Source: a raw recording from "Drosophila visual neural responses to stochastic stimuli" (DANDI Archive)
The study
The authors image neurons of the motion-detection circuit in the optic lobe of living fruit flies viewing visual stimuli. In some flies they alter ion channel expression in single cell types, to ask how the timing of excitatory and inhibitory inputs relates to the speed tuning of motion detection.

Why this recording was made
It belongs to the set on Tm3, an excitatory medulla input to the T4 motion detectors. This is a female control fly with no manipulation listed; other files carry RNAi or a driver control. Tm3 neurons express GCaMP6f (brighter when calcium rises; 930 nm excitation). Single greyscale fluorescence panel; no label names the structures in view. The session used visual stimuli, but what was shown during this clip, and when, is not stored. The clip lasts 59.69 s (195 frames, about 0.31 s apart, each averaging 4 raw frames at a stated 13 Hz; the series header's 3 Hz is taken as an error), excerpted from a longer recording. Averaging hides faster changes. Stored frames appear already motion-corrected, so black margins or jumps may occur; horizontal stripes or uniform flicker are probably stray stimulus light. 1 px smoothing, fixed contrast, 2x enlargement; no bleaching correction. Scale not recorded; orientation may be rotated or mirrored.

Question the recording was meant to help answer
Does Tm3 calcium fluorescence change during a session with visual stimuli, and if so, where and with what time course?

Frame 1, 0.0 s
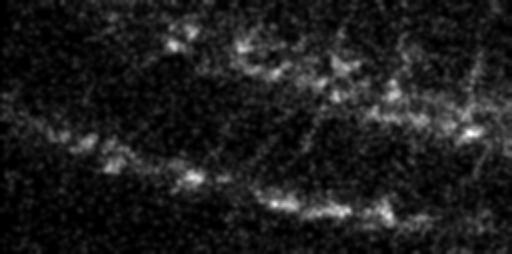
Tm3 neurons, repeated across the columns of the fly's medulla, carry the brightening (ON) signal to T4, the first direction-selective cells of the ON pathway. Other work shows that Tm3 collects input, notably from the lamina cell L1, in the outer medulla, excites T4 dendrites in layer M10 through cholinergic synapses, and continues to the lobula. T4 compares this fairly fast excitation with inputs of different timing from neighbouring points in space, so Tm3's kinetics help set motion tuning. This fly is an unmanipulated control, and GCaMP6f reports Tm3 calcium while visual stimuli may be playing.

Here the Tm3 arbors form two roughly parallel strata, a broad, broken one and a thinner, more continuous one, separated by a dim zone crossed by faint oblique neurites. These are probably the outer medulla arbors and the M9/M10 output arbors, joined by axons running along the columns, but no label confirms the layers or which is which. Within each stratum, bright clumps are probably arbors or terminals of one or a few columns. Their brightness could reflect higher calcium, more indicator or better alignment with the focal plane. One frame cannot separate these, so it gives a starting reference and does not show whether the cells are responding.

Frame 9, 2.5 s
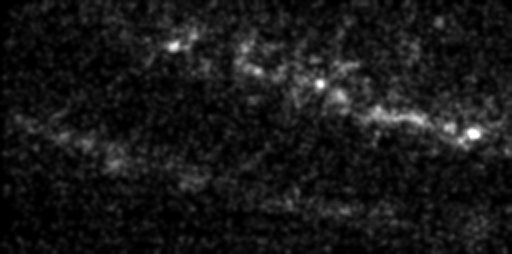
The labelled arbors do not change together here, so calcium is not following one time course through all layers. The thin stratum fluctuates to 1.5 s, then loses about half its signal by 2.5 s, and the half opposite the broad stratum's inner strip falls up to 0.6 s before the other half. The outer clumps of the broad stratum peak at 1.5 s and also halve by 2.5 s. The inner strip and spots do the reverse: they rise between 0.9 and 1.5 s and stay high.

The thin-stratum clumps and the oblique neurites, probably axons, fade where they lie. Calcium falling in the outer arbors and probable M9/M10 outputs of the same Tm3 cells would do this, perhaps as visual drive weakens, and GCaMP6f can decay this fast. The inner-edge signal would then belong to another Tm3 compartment, or to other labelled neurons, with the opposite sign. A shift of the brain in depth could also swap structures, but should blur the thin clumps or bring in new neurites. Clumps that keep their width and neurites that keep their course would favour calcium. No stimulus time is known.

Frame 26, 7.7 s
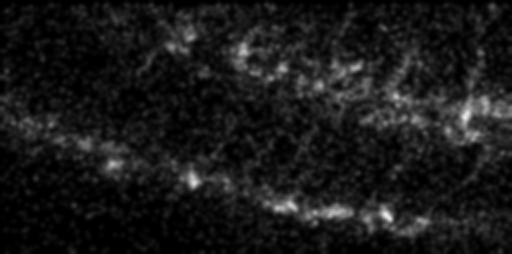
The Tm3 output arbors spend about 4 s at a low, steady level and then brighten again, which now looks more like calcium than like the brain leaving the focal plane. From 2.8 to 6.2 s the thin stratum stays at well under half its starting signal and the broad stratum's outer clumps at about half, with little fluctuation, while the inner strip and spots stay high. The dim thin clumps are as narrow as before and in the same places, and the faint oblique neurites keep their courses. Defocus should widen the clumps and lose the neurites; a lower gain on the same structures fits a fall in Tm3 calcium.

Recovery starts at 6.5 s and continues to 7.7 s, when the thin stratum is more than twice its low level and the outer clumps have also risen. The inner-edge spots fall most between 6.5 and 7.1 s, before the thin stratum has regained much. A steady level giving way to renewed activity suggests that excitation of Tm3 has resumed, as a stimulus switching on would do. A small movement could still contribute to the exchange within the broad stratum.

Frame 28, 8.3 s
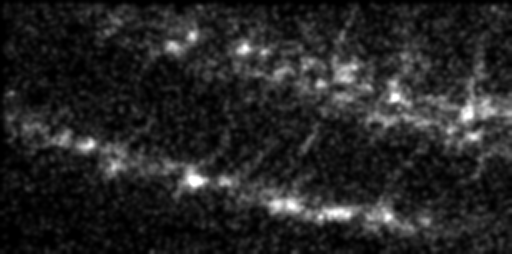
The Tm3 arbors brighten in both strata within one frame at 8.3 s, probably as calcium rises through outer arbors, axons and output arbors at once. At 8.0 s the thin stratum is already well recovered, while the broad stratum looks diffuse because its inner-edge spots are near their lowest. One frame later the thin stratum gains about 45%, the broad stratum's outer clumps about 50%, and a short oblique neurite, probably a Tm3 axon segment, brightens on its existing course between them. The inner-edge spots rise too, the first time they join the thin stratum in a clear increase.

GCaMP6f can rise this fast, and the tissue between and beyond the layers brightens only slightly, so a field-wide flash does not explain it. Structures that look newly sharp lie where they lay before, so stronger signal accounts for most of that. Many columns rising together suggests a common drive, such as a change in light over much of the visual field, but one event without a stimulus time cannot show that.

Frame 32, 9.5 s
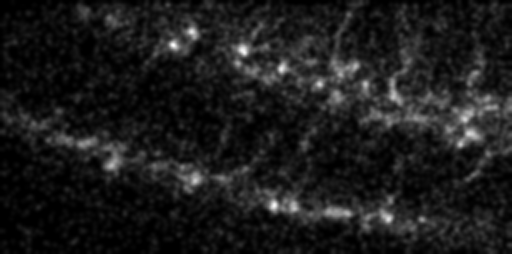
The Tm3 compartments come down from the 8.3 s peak at different rates, with the output arbors losing calcium sooner than the outer ones. By 8.9 s the thin stratum has lost about a third of its signal, most of all in the half opposite the inner strip, with its clumps in order. A brief calcium rise decaying in the probable M9/M10 arbors would look like this, since GCaMP6f can fall that quickly. The same half partly rebrightens at 9.2 s and dims again by 9.5 s, so activity continues to fluctuate.

The broad stratum's outer clumps fall only about 15%, and the inner-edge spots peak at 8.6 to 8.9 s and decline later. The slender bent neurites above the broad stratum, probably Tm3 processes running outward along the columns, remain on their courses and stand out more as the diffuse signal around them thins; they do not themselves gain over 8.3 s. Different timing in different compartments, or overlapping neurons, explains this without moving the tissue. It is still not tied to a stimulus.

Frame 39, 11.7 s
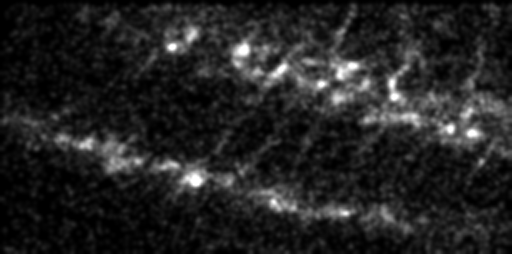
The Tm3 arbors brighten in both strata over about 1 s, another probable calcium rise shared by outer and output compartments. Both peak briefly at 10.2 s and are dim at 10.5 s; then the thin stratum and the broad stratum's outer clumps climb to about one and a half times that level by 11.4 s. A bent neurite entering the broad stratum keeps its course while its base brightens strongly, and neighbouring clumps rise in place, as excitation of Tm3 cells across many columns would produce. The rise is slower than the one-frame jump at 8.3 s.

The inner-edge spots follow a different time course. They stay near their lowest at 10.5 to 10.8 s while the other arbors are already rising, then nearly triple by 11.7 s. At that moment the thin stratum has levelled off, and its half opposite the inner strip is starting to fall. This delay argues against one movement refocusing everything together, and suggests that the inner edge carries a separate signal, from another Tm3 compartment or other labelled neurons. Without stimulus times, the rise cannot be called a visual response.

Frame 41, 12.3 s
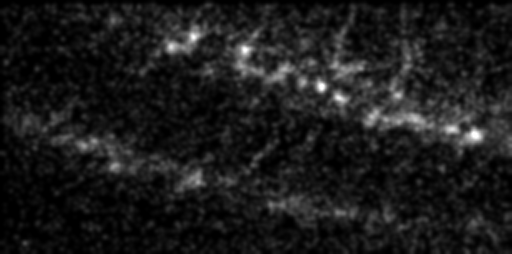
The Tm3 arbors lose the brightness they gained by 11.7 s, probably because calcium falls as excitation stops. The thin stratum drops to about half by 12.3 s, its brightest clump included, with the half opposite the inner strip leading by about a frame or two. The broad stratum's outer clumps fall by about a third, the bent neurite's base dims, and a fainter, longer process shows above it. GCaMP6f decaying from a shared rise would produce a fall at this speed.

The inner strip, end spots and two compact spots nearby do not fall: having risen by 11.7 s, they stay high while the arbors around them dim. The sequence repeats the one at 1.5 to 2.5 s in the same order: inner edge up, outer clumps at a peak, then a fall that starts in one half of the thin stratum. A repeated order, with structures in their old places, suggests the same drive to the circuit being withdrawn a second time, about 10 s after the first. If calcium is the cause, the thin stratum should now stay low and steady with its clumps still narrow and in order.

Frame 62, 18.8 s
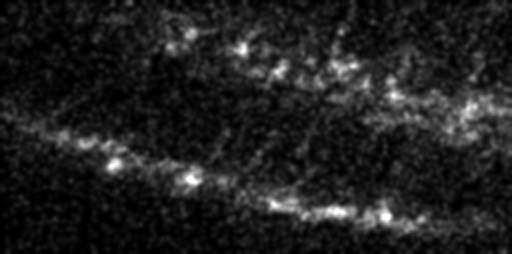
The Tm3 output arbors pass a second low, steady phase, from about 12.9 to 16.3 s, and then become active again. Through it the thin clumps stay in the same order and about as narrow as before, and the oblique neurites, probably axons, keep their courses at lower brightness. This is what lower Tm3 calcium should look like, and not what defocus should look like. At 16.6 s the thin stratum more than doubles within one frame, about 10 s after the recovery that began at 6.5 s.

The renewed phase is not steady. Thin stratum and outer clumps dip together at 18.2 s and are bright again at 18.8 s, when the oblique neurites also stand out. The inner-edge spots lose some signal at 16.6 s but return to their high level at 17.5 to 17.8 s while the thin stratum is bright, then drop by 18.5 s. One movement exchanging the two groups could not easily leave both bright at once, so they probably carry separate calcium signals. A steady phase alternating with a fluctuating one resembles a stimulus switching on and off; another change near 22 s would support a fixed cycle.

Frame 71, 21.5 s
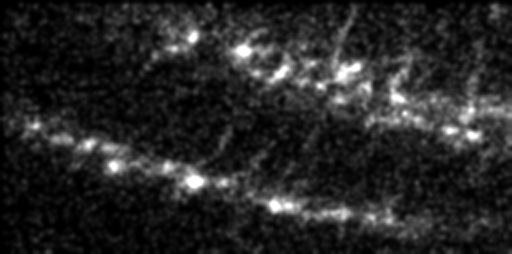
Tm3 arbors brighten and dim together in both strata more than once, the clearest sign yet of calcium changes shared by the outer and probable output compartments. Both fade from 18.8 to 19.7 s, brighten by 20.3 s, fall again by 20.9 s and are very bright at 21.5 s, when the outer clumps reach their highest level so far. The thin clumps keep their order and the bent outer neurites their courses throughout. The background beside the layers changes by only a small fraction of this, so a field-wide flash is not the cause. Repeated excitation of many columns, for example by changing light, could drive these pulses, with GCaMP6f rising and decaying in roughly a second or less.

The inner-edge spots again run on their own schedule: they are at their lowest near 19.4 and 20.9 s, while the other arbors are only partly down, and more than double by 21.5 s as those peak. At 21.5 s the thin stratum's half opposite the inner strip has stopped gaining while the other half still rises. No stimulus times link these pulses to vision directly.

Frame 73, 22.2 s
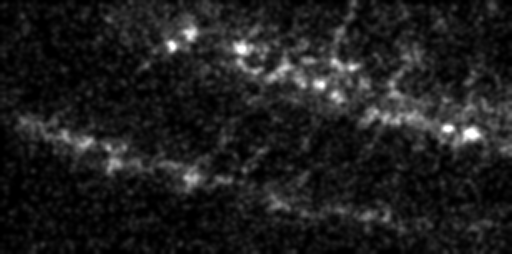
The Tm3 arbors lose the 21.5 s brightness in the same order as before, probably as calcium falls when excitation stops. The thin stratum's half opposite the inner strip drops first, to less than half by 22.2 s, while the other half still keeps about 60%; the clumps stay in order. The broad stratum's outer clumps and the bases of the bent outer neurites fall by about a quarter. GCaMP6f decaying after a shared calcium rise fits this speed.

The inner edge moves the other way and is slightly brighter at 22.2 s than at 21.5 s, with the end pair of spots and two compact spots farther along standing out. The oblique neurites dim but remain traceable. An opposite signal in another Tm3 compartment or other labelled neurons explains this better than a change of focus.

This meets the timing raised earlier: the fall began just before 2, 12 and 22 s. A cycle of about 10 s is therefore probable, and such timing suits a repeating stimulus, although an internal rhythm is not excluded.

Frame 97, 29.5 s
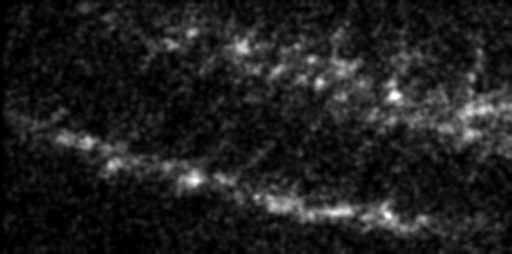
The Tm3 arbors complete a third low phase, so the 10 s cycle is well supported. From 23.1 to 26.2 s the thin stratum is steady at its low level and the inner strip and spots are high. As before, the dim clumps keep their places and widths and the faint oblique neurites their courses, which indicates lower calcium in tissue that has not left focus.

Activity returns at 26.5 s, 10 s after the last return, with a small rise in both halves of the thin stratum and in the broad stratum's outer clumps. The climb is uneven: the half opposite the inner strip leads at 27.1 s, both strata pulse at 28.0 s, fall at 28.6 s and are bright by 29.5 s. The inner edge stays high through the 26.5 s rise, falls at 27.1 s, partly recovers and is lowest at 28.6 to 28.9 s. The late arbor brightening at the base of a bent neurite comes with the thin stratum, as expected if outer and output arbors belong to the same Tm3 cells. Such regular switching points to a timed stimulus, with the uneven climb perhaps reflecting its changing content.

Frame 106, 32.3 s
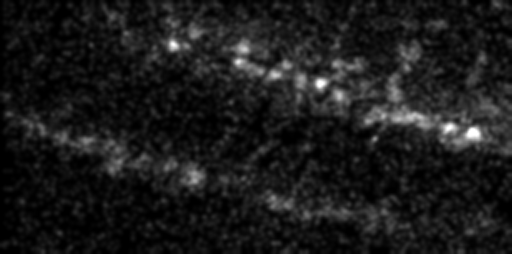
The Tm3 arbors begin a fourth low phase on time, with the same order of events, probably because their excitation stops again. A moderate pulse peaks at 30.5 s, chiefly in the broad stratum's outer clumps and the thin-stratum half away from the inner strip. Both strata are dimmer through 31.4 s, and a last, smaller pulse follows at 31.7 s. The thin stratum then falls by almost half by 32.3 s, and the half opposite the strip again goes first.

The inner-edge spots are already high at 30.8 s and highest at 32.3 s, when the other arbors are falling. Oblique neurites, probably axons, remain visible at 32.0 s and dim with the arbors they join, as a calcium fall throughout Tm3 would predict. The lead of one half at each fall could mean that its columns view a part of the visual field where the drive ends differently, or that calcium clears faster there. The recurrence near 2, 12, 22 and 32 s is what a timed stimulus would produce, but no record of it is available here.

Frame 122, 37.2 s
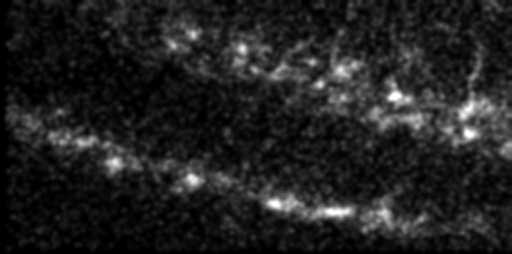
The Tm3 arbors complete a fourth low phase and then resume activity, and the phases now look roughly equal at about 5 s each. From 32.6 to 36.3 s the thin stratum is low and steady along its whole length, while the inner strip and end spots stay high. Clump widths and positions and the courses of the dim oblique neurites are unchanged, so the fall is in signal, probably calcium, with the tissue still in focus.

The return starts at 36.6 s, 10 s after the previous one, and is quicker: by 37.2 s the thin stratum is more than three times its low level in both halves and the outer clumps have doubled. A bent outer neurite brightens strongly at its base. The inner-edge spots fall by about a fifth at the first step and then hold near there. The oblique neurites lag the thin stratum, only slightly brighter at 37.2 s, perhaps because thin processes carry little indicator. Equal phases with sharp starts suit a stimulus alternating every 5 s, with Tm3 excited in one half of the cycle; an internal rhythm would have to be unusually regular.

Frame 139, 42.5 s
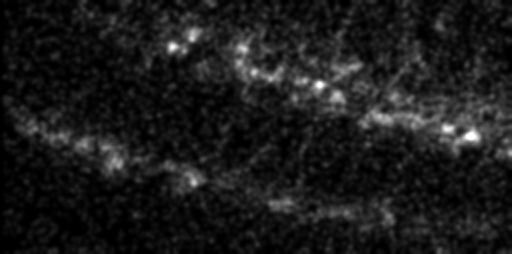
The Tm3 arbors fluctuate together through the active phase, probably following changing excitation, and begin a fifth low phase on schedule near 42 s. Both strata sink by 38.5 s, are bright at 38.8 to 39.1 s, fade by 40.6 s and only partly recover by 41.8 s. Thin-stratum clumps keep their order, the outer clumps rise and fall with them, and the oblique neurites are clear at 39.1 s, when the thin stratum is at its brightest. All this fits calcium pulses shared along whole Tm3 cells and across many columns.

The inner-edge spots vary less: they change little during the 38.2 to 38.5 s dip and are lower while the other arbors peak. From 41.2 s they climb, and by 42.5 s they stand out while the thin stratum has fallen to about two thirds of its 41.8 s level. That fall is again led by the half opposite the strip. The order, inner edge up, last pulse in the outer clumps at 41.8 s, then decay of the thin stratum from one half, is now familiar and points to one repeated event in the drive to these cells.

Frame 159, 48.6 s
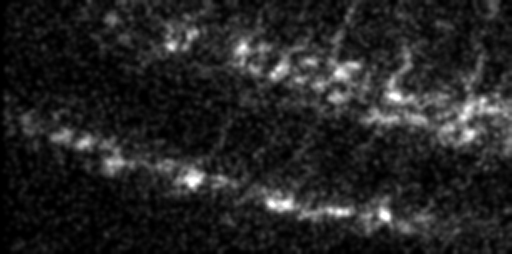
The Tm3 arbors complete a fifth low phase on the 10 s cycle and become active again in steps, probably as calcium climbs under renewed drive. From 43.1 to 46.2 s the thin stratum is low and steady with its clumps in place, and the inner edge is high. The end pair of spots is bright enough to be clipped here, so small swings in it would be missed, but neighbouring inner-edge spots are steady too.

The thin stratum begins to rise near 46.5 s, pauses at 47.4 s, doubles the low level by 47.7 s and peaks at 48.6 s together with the outer clumps. The inner-edge spots lose about a third of their signal by 47.4 s, before most of that rise, and then join the 48.6 s peak. As the pair dims, a branched arbor beside it brightens with the outer clumps; this arbor is in the same place in every active phase, so it need not have moved into focus. The half opposite the strip is brighter at 47.7 s because it always carries more signal when active; it shows no special early return here. The 48.6 s pulse resembles the 8.3 s jump, probably a shared calcium rise.

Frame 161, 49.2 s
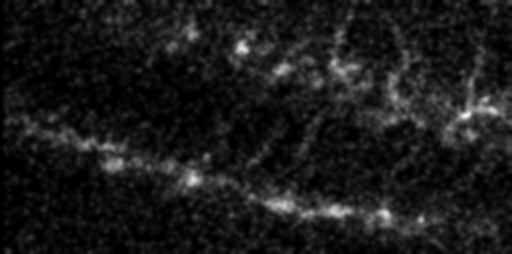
The Tm3 arbors lose the shared brightness of 48.6 s within about 0.6 s, probably through calcium decay. The thin stratum falls by about a fifth in both halves, mostly by 48.9 s, with its clumps in order, and the broad stratum's outer clumps fall by about a quarter. This is what GCaMP6f should show after a brief rise shared by outer and output arbors. The inner-edge spots fall further, to about half, so the inner strip and end spots almost merge into the surrounding arbor by 49.2 s.

The bent neurite loses its bright base but can be followed outward, and near the far end a straight neurite joins a sharp, arching pair of branches. These processes run where they ran before and do not gain signal over 48.6 s; they stand out because the clumps and spots beside them have dimmed. The oblique neurites, probably axons, likewise stay on course without becoming brighter. A change of focus is therefore not needed. The decay is quick enough that pulses at this spacing should remain distinct, and averaging may hide faster ones.

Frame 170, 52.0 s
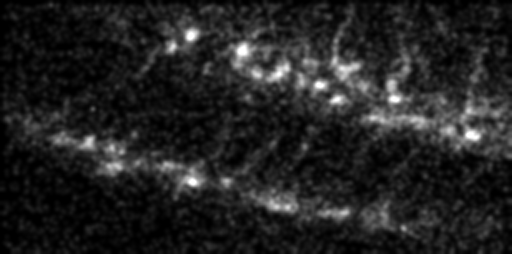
The Tm3 arbors pulse, dim together, rebrighten and then begin a sixth low phase on schedule near 52 s, probably as the drive to the circuit changes in the same order as before. After a peak at 49.5 to 49.8 s both strata sink to a low at 51.1 s and are bright again by 51.7 s, with the thin stratum's clumps in order and the bent neurites on the same courses. A calcium fall and rise shared by many columns explains this, since the background hardly changes.

Similar dips and recoveries came at 10.5, 20.9 and 40.6 s, each 1 to 2 s before a low phase. Locking to the cycle suggests that a change of stimulus ends each active phase with one more burst of Tm3 excitation. The inner-edge spots are lowest at 51.4 s, when the other arbors have begun to rise, and more than double by 52.0 s. By then the thin-stratum half opposite the strip has fallen by about a quarter while the other half has not yet fallen. This repeats the order near 32 and 42 s, a stereotyped calcium sequence.

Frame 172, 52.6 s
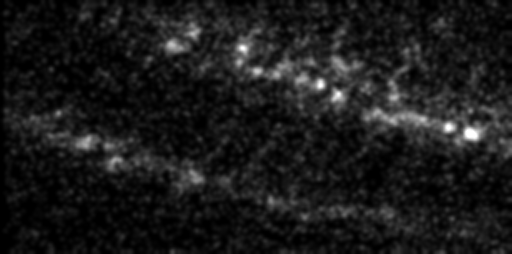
The Tm3 arbors move fully into the sixth low phase, probably as calcium clears after the 51.7 s burst. The half of the thin stratum opposite the inner strip has lost over 40% of its peak by 52.3 s and more than 60% by 52.6 s, when it is the faintest part; the other half follows a frame or two later. Thin-stratum clumps stay in order. The broad stratum's outer clumps fall by over a third between 52.0 and 52.6 s. GCaMP6f decaying over roughly half a second fits all of this.

The inner strip and end spots stay high, and the end pair looks compact and bright as the arbors around it dim. The outer neurites and the oblique neurites in the dim zone fade but can still be found on their courses. Continuous decay in one set of arbors, with the other set already risen and steady, makes a separate change of focus unnecessary. The inner edge therefore probably reports an opposite-sign signal, and whether it belongs to Tm3 or to other labelled neurons is open.

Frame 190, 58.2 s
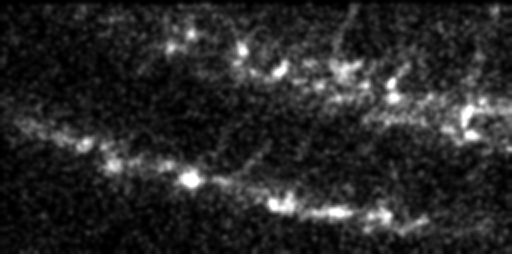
The Tm3 arbors complete a sixth low phase on the 10 s cycle, and activity returns with a strong, probably calcium-driven burst. From 53.5 to 56.3 s the thin stratum is low along its whole length and the inner strip and end spots are high, with only modest fluctuations. Clumps and dim oblique neurites again keep their places.

The return begins at 56.6 s, 10 s after the last, with a small rise in both halves of the thin stratum and in the broad stratum's outer clumps while the inner edge is still high. The arbors sag at 57.2 s, and the inner edge falls by about a third by 57.8 s. Then, in one frame at 58.2 s, the thin stratum and outer clumps both about double, to the brightest level of the clip. A bent neurite's base intensifies, a branched arbor stands out beside the end pair, and oblique neurites, probably axons, brighten on their usual courses. The inner edge rises with them. All Tm3 compartments rising together without moving suggests strong excitation across many columns. Tm3 fluorescence clearly cycles; a visual cause is likely but no stimulus record confirms it.

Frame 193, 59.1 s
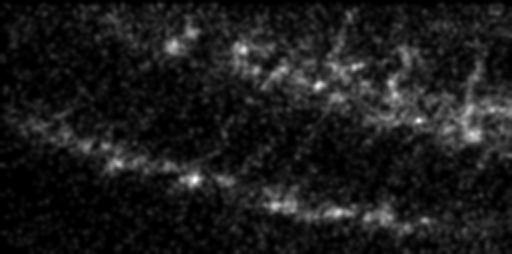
The Tm3 arbors lose the strong brightness of the 58.2 s burst over about 0.9 s, probably through calcium decay. The thin stratum has lost about a fifth by 58.5 s, while the broad stratum's outer clumps hold until then and fall by 58.8 s. By 59.1 s both have lost over a third, with most thin-stratum clumps still in order. GCaMP6f falling after a shared calcium rise would do this, and the earlier start in the thin layer suggests that the probable output arbors lose calcium sooner than the outer ones, as they also seemed to after 8.3 s.

The inner-edge spots decline only slightly. The straight neurite near the far end stays traceable as the branched arbor at its base fades, and at 59.1 s a fine oblique process, probably an axon, can be followed through much of the dim zone. These lie on courses seen before, so they do not by themselves indicate a new depth.

Bursts like this one near the start of active phases and at their ends, each decaying in about a second, are superimposed on the slower 10 s cycle. Both are probably calcium.

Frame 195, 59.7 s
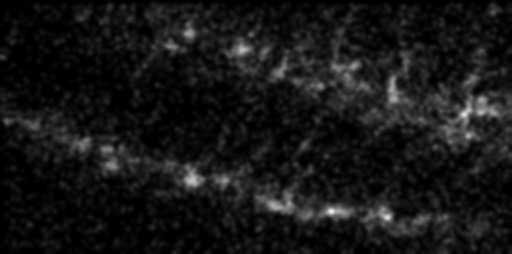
The Tm3 arbors keep dimming to 59.4 s and then recover a little, so activity is still fluctuating within the active phase when the clip ends. At 59.4 s the thin stratum is below half of its 58.2 s peak and the broad stratum's outer clumps are down by about half, as calcium decaying after that burst would give. The bent and straight outer neurites and an oblique process, probably an axon, remain on their usual courses.

By 59.7 s the thin stratum and the outer clumps regain about a quarter, with clumps in order. A compact branched arbor stands out again at the base of the straight neurite, which itself becomes patchy, and the bent neurite is reduced to a short bright segment and a faint outer part. The inner-edge spots stay near their lowest, unlike in the low phases, when they are high. A small shared calcium rise with the inner edge down matches the fluctuations seen earlier in active phases and is too small to call a new burst. The clip ends before a seventh low phase could test the cycle near 62 s.

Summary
Tm3 neurons relay brightening signals from the outer medulla to T4 motion detectors in M10, as other work shows (PMC5435463). Here GCaMP6f fills two strata, probably Tm3's outer arbors and M9/M10 outputs, joined by oblique axons.

The arbors alternated between two states every 10.0 s. Near 2, 12, 22, 32, 42 and 52 s the thin stratum fell to a low, steady level, and near 6.5, 16.6, 26.5, 36.6, 46.5 and 56.6 s it became active again. In the active state it was about 2.6 times as bright, and the broad stratum's outer clumps about twice as bright. The broad stratum's inner strip and spots did the opposite, losing roughly a quarter. In every low phase the thin clumps kept their places and about the same width, and the oblique axons their courses, so the main change is probably calcium and not a shift in depth.

Within active phases both strata rose and fell together over about a second or less, notably at 8.3, 11.4–11.7, 20.3, 21.5, 39.1, 48.6, 51.7 and 58.2 s. The clip ended in an active phase.

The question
Yes, with visual cause probable but unproven. Tm3 fluorescence changes strongly along the thin stratum, the outer clumps of the broad stratum and the axons between them. It has two time scales: a 10 s cycle with phases of about 5 s, and shared pulses in the active phase, some rising within one 0.3 s frame. The thin stratum falls to half in about 0.6 s when activity stops; averaging hides faster changes. The background beside the layers hardly changes, so stray light does not explain it.

A timed stimulus is the likely driver. Clear cycles near 10 s also occur in two other control flies and a slowpoke-RNAi fly of the same dataset. Counted from the start of each recording, the two controls are in step with this fly to within about 0.6 s; the RNAi fly is not. A rhythm generated by each fly should not agree so well, but the stimulus record is missing. A small movement contributing to the exchange within the broad stratum cannot be excluded without a calcium-independent marker.

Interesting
1. The inner edge of the broad stratum has the opposite sign: high and steady when the rest is low, and during active phases often lowest just before the other arbors peak. Some inner-edge spots in another control also dim in the active state. It may be a different Tm3 compartment or other labelled neurons. Confidence is moderate that it is a separate signal, low on its identity. Label single Tm3 cells, with tdTomato to exclude focus, and present light steps.

2. Active phases end with a burst: the outer clumps peak at 1.5, 11.7, 21.5, 31.7, 41.8 and 52.0 s, just before each fall. The switch of stimulus may itself excite Tm3, or the inner-edge rise at the same time may reflect a shared input. Confidence is moderate in the timing, low in the cause. Align calcium to the stimulus record and vary the light level between phases.

3. The thin-stratum half opposite the inner strip falls up to 0.6 s before the other at all six ends, but does not lead consistently at the returns. Its columns may view a different part of the stimulus, or clear calcium faster. Confidence is moderate for the order. Map receptive fields column by column and compare decay after a full-field step.

